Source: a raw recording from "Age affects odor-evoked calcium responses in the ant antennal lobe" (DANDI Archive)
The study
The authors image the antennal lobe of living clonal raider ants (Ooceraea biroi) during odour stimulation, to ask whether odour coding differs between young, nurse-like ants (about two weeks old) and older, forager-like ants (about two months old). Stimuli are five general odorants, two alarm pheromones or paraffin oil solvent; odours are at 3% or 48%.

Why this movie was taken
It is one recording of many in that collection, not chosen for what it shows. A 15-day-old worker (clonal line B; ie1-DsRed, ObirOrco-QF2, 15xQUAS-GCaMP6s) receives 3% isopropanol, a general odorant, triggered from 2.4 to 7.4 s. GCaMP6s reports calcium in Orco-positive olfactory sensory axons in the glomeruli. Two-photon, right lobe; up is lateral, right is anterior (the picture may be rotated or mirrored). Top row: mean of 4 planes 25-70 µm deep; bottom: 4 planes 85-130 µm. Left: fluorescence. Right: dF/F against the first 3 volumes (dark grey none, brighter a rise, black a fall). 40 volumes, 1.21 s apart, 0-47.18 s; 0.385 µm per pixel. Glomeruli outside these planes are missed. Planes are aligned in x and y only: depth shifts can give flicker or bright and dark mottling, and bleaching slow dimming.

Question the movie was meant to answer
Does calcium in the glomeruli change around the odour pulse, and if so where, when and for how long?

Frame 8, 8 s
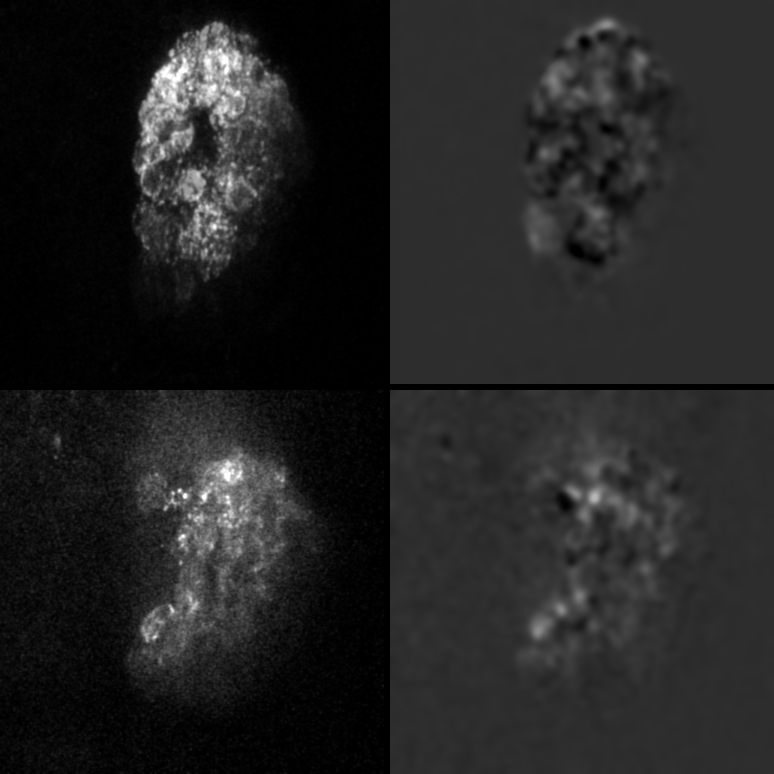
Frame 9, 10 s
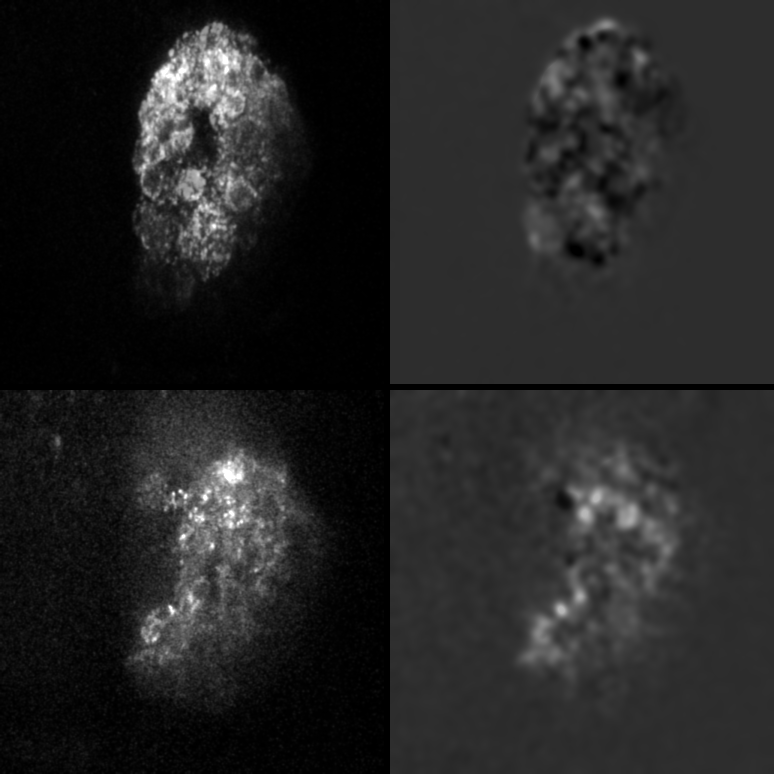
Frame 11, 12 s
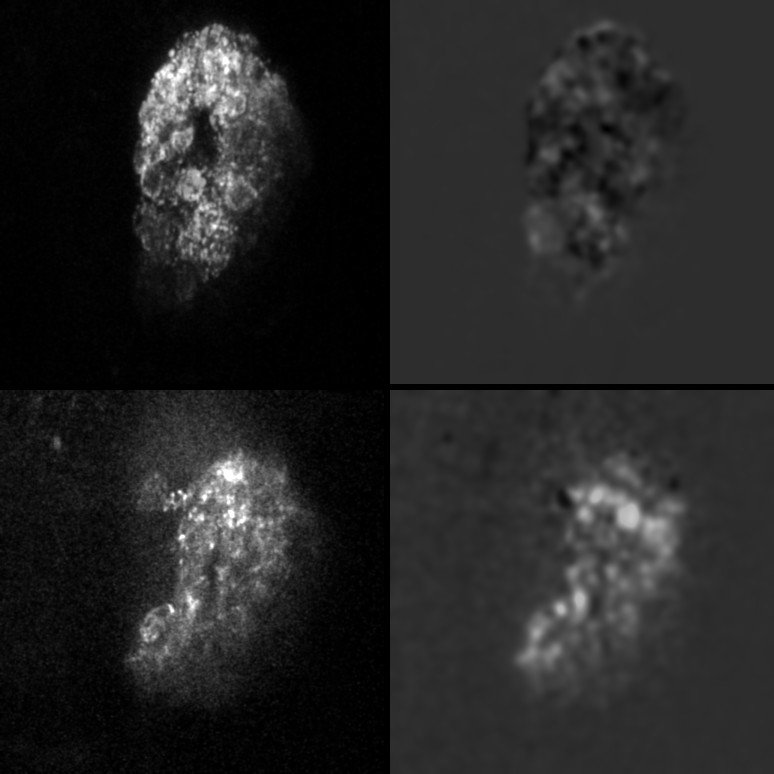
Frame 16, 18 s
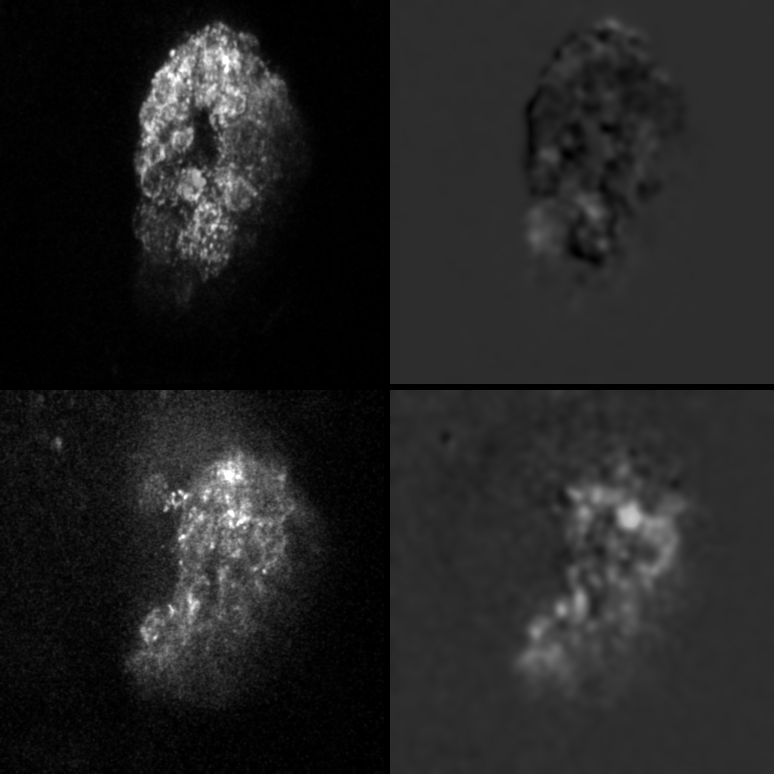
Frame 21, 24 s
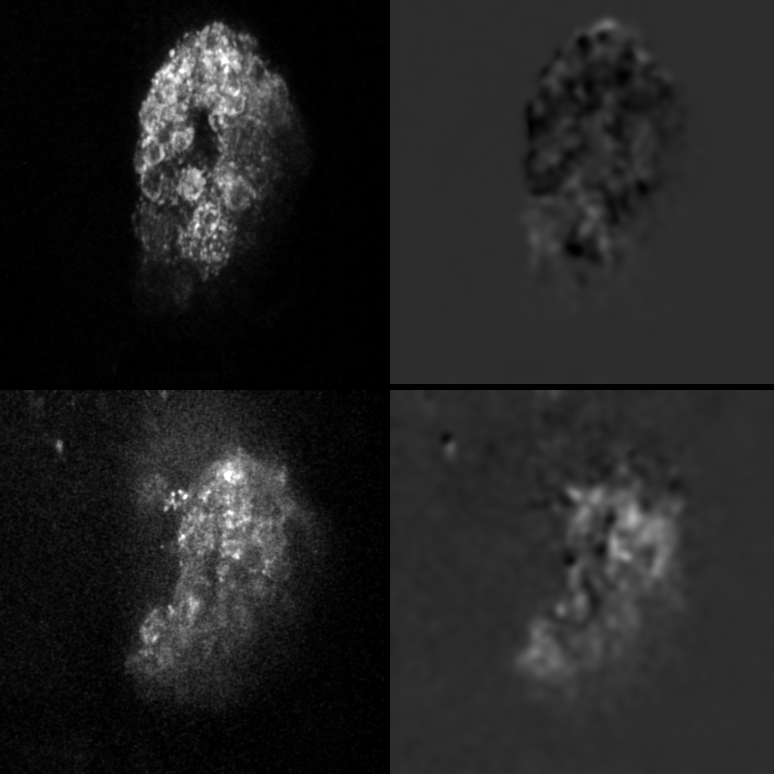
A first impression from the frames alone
Broad, slow deep calcium rise that peaks about five seconds after the odour valve closes. Seen: the deep sensory axons rise weakly during the pulse, steeply from 8 to 10 s, peak near 12 s across about two thirds of the deep lobe, then fade in place over 20-30 s. The superficial lateral glomeruli are already recovering by then, so arrival time at the antenna alone does not explain the lag. Established: one glomerulus collects one receptor type, and GCaMP6s decays in seconds, so a weak general odorant should normally give discrete, faster responses. Inference: residual odour may favour sensitive receptors, or deep terminals may clear calcium slowly. A shared, less receptor-specific process (neuromodulation, local ionic change, antennal movement after the puff) could also raise calcium broadly. Per the notes, a second isopropanol trial in this ant repeats it, but two other young ants do not show it around the pulse, and one brightens deep only after about 35 s.

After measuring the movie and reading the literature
Slow, broad smell response deep in ant brain
In three of three recordings from one young ant, smell-sensing nerve endings deep in the antennal lobe light up slowly and broadly after an odour puff, peaking several seconds after its commanded end; the other three ants checked did not show this around the puff, and the cause is untested.

What is missing comes first: no solvent or no-odour trial, odour trace or calcium-independent channel was available, so the cause of this response is untested.

What is seen: in this 15-day-old worker, 3% isopropanol gives two signals with different timing. Superficial glomeruli peak at 6 s and are near baseline by 12 s. Deep axons reach half-height at 9.0 s and peak at 12.1 s; half-decay is 9.7 s for the median region and 15.7 s for the mean of the strong blocks. At 12 s, 56% of the deep lobe is at least 20% brighter. Some of the weak early deep rise is probably scattered light from above, and the steep 8-10 s step is in one of two isopropanol trials.

The slow deep rise is in 3 of 3 movies of this ant, including 3-hexanone, fourfold larger. It is in 1 of 4 ants: neither of two other young ants given the same odour shows it around the pulse, and the old ant given pheromone lacks it. I claim nothing about young ants in general.

Could processing make it? Each slab averages four planes 15 µm apart, with smoothing, so separate glomeruli can merge and look broader; the area fraction is not a fraction of glomeruli. Deep planes probably scan later within each 1.2 s volume, too little to give a 6 s lag. Depth was not corrected. Deep structure drifts during the rise and does not recover, and peak and drift maps correlate at 0.56. Against depth as the main cause, no frame-to-frame break occurs and brightness returns while structure stays changed. I cannot exclude a smooth shift.

I favour an ordinary broad odour response with slow kinetics, about 70%. The authors take their peak at about 10-16 s and report very broad responses to these two odorants in young ants at 48%. Prolonged and off-type axon calcium is common in Drosophila, though there positive examples fell back within 20 s. Late odour arrival helps only weakly: fitted onsets are 4.8, 2.4 and 2.5 s. The contrast with superficial axons needs receptor- or terminal-specific kinetics, which I infer.

A shared deep process also fits: maps for two odorants are as alike as two isopropanol maps, but the similarity falls to 0.40-0.58 once brightness and position are removed, and block timings of the two isopropanol trials overlap. In another young ant a deep region brightens from about 34 s. That is one recording, with its own structural change, and remains a lead.

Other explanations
1. A shared, less receptor-specific deep process recruited by odour (coupling, modulation, ionic change), about 15%. For: one component holds 91-98% of variance; isopropanol and hexanone maps are as alike (r 0.68, 0.78) as two isopropanol maps (0.64); half-rises 6.2, 7.1, 9.0 s in one ant; in another young ant a deep region brightens with 10/50/90% rise at 34.1/36.5/42.6 s while superficial frame-to-frame structure stays at 0.93-0.98. Against: broad receptors and one odour time course would give the same; map similarity falls to 0.40-0.58 without baseline brightness and position; block half-rises of the two isopropanol trials overlap (8.3-10.1 and 5.5-9.8 s); the late event is 1 of 1 recording of that ant, deep structure there falls to 0.52 at its height, and its blocks flicker before it.
2. Depth shift or swelling, about 10% as the main cause. For: structure drifts with the rise and does not recover; peak and drift maps correlate. Against: no frame-to-frame break, brightness returns while structure stays changed, same-signed repeats in the same ant. A smooth, repeatable shift is not excluded.
3. Air-puff, mechanosensory or solvent response, about 5%. Not testable here. Against: amplitude differs about fourfold between odorants; the authors say each ant had constant baseline with paraffin oil.
4. Scatter from superficial glomeruli: part of the 5-7 s deep rise only.

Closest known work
Nearest: PMC11265976 (opened): same line, odorants and data; broad isopropanol and 3-hexanone responses in young ants, late peak window. Left as new: the slow-deep versus fast-superficial timing at 3%, in 1 ant, and the late deep event in 1 other.
PMC5960692 (opened): Drosophila sensory axon calcium with PID-checked pulses; on, off and prolonged responses are all common (medians 25, 44, 27%). Differs, and partly against my reading: positive responses in the example glomeruli fell rapidly and reached baseline within a 20 s recording.
PMC6581506 (opened in passages): Drosophila; terminal calcium sustained on long timescales, kinetics differ between glomeruli. Differs: sustained or fluctuating stimuli.
PMC2841603 (opened): carpenter ant; some responses peak after the stimulus and return over several seconds. Differs: projection neurons, 1 s pulse, and most responses rise quickly.
PMC6157317 (opened in passages): morphological evidence for gap junctions among carpenter ant sensillum neurons; no imaging of such an event.
PMC13733831 (abstract only): synchronous sawtooth sensory-neuron events in late ant pupae; a lead only.
The authors' earlier study (Hart et al., reference 18) was not found by search and not read.

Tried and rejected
Sudden depth jump at 8-10 s: not supported, no drop in frame-to-frame structure; slow depth drift is not rejected. Saturation and x-y drift: rejected for the main movie. Bleaching: wrong sign for the rise; the superficial slab declines about 10% over the clip, so the decay may be slightly overstated in speed. A single kinetic model: fitted onsets disagree between trials. Odour-independence of the map: not settled. A check failed on an import; a check tried a guessed id not in the open collection, and searches 18, 22 and 28 did not find the earlier Hart paper.

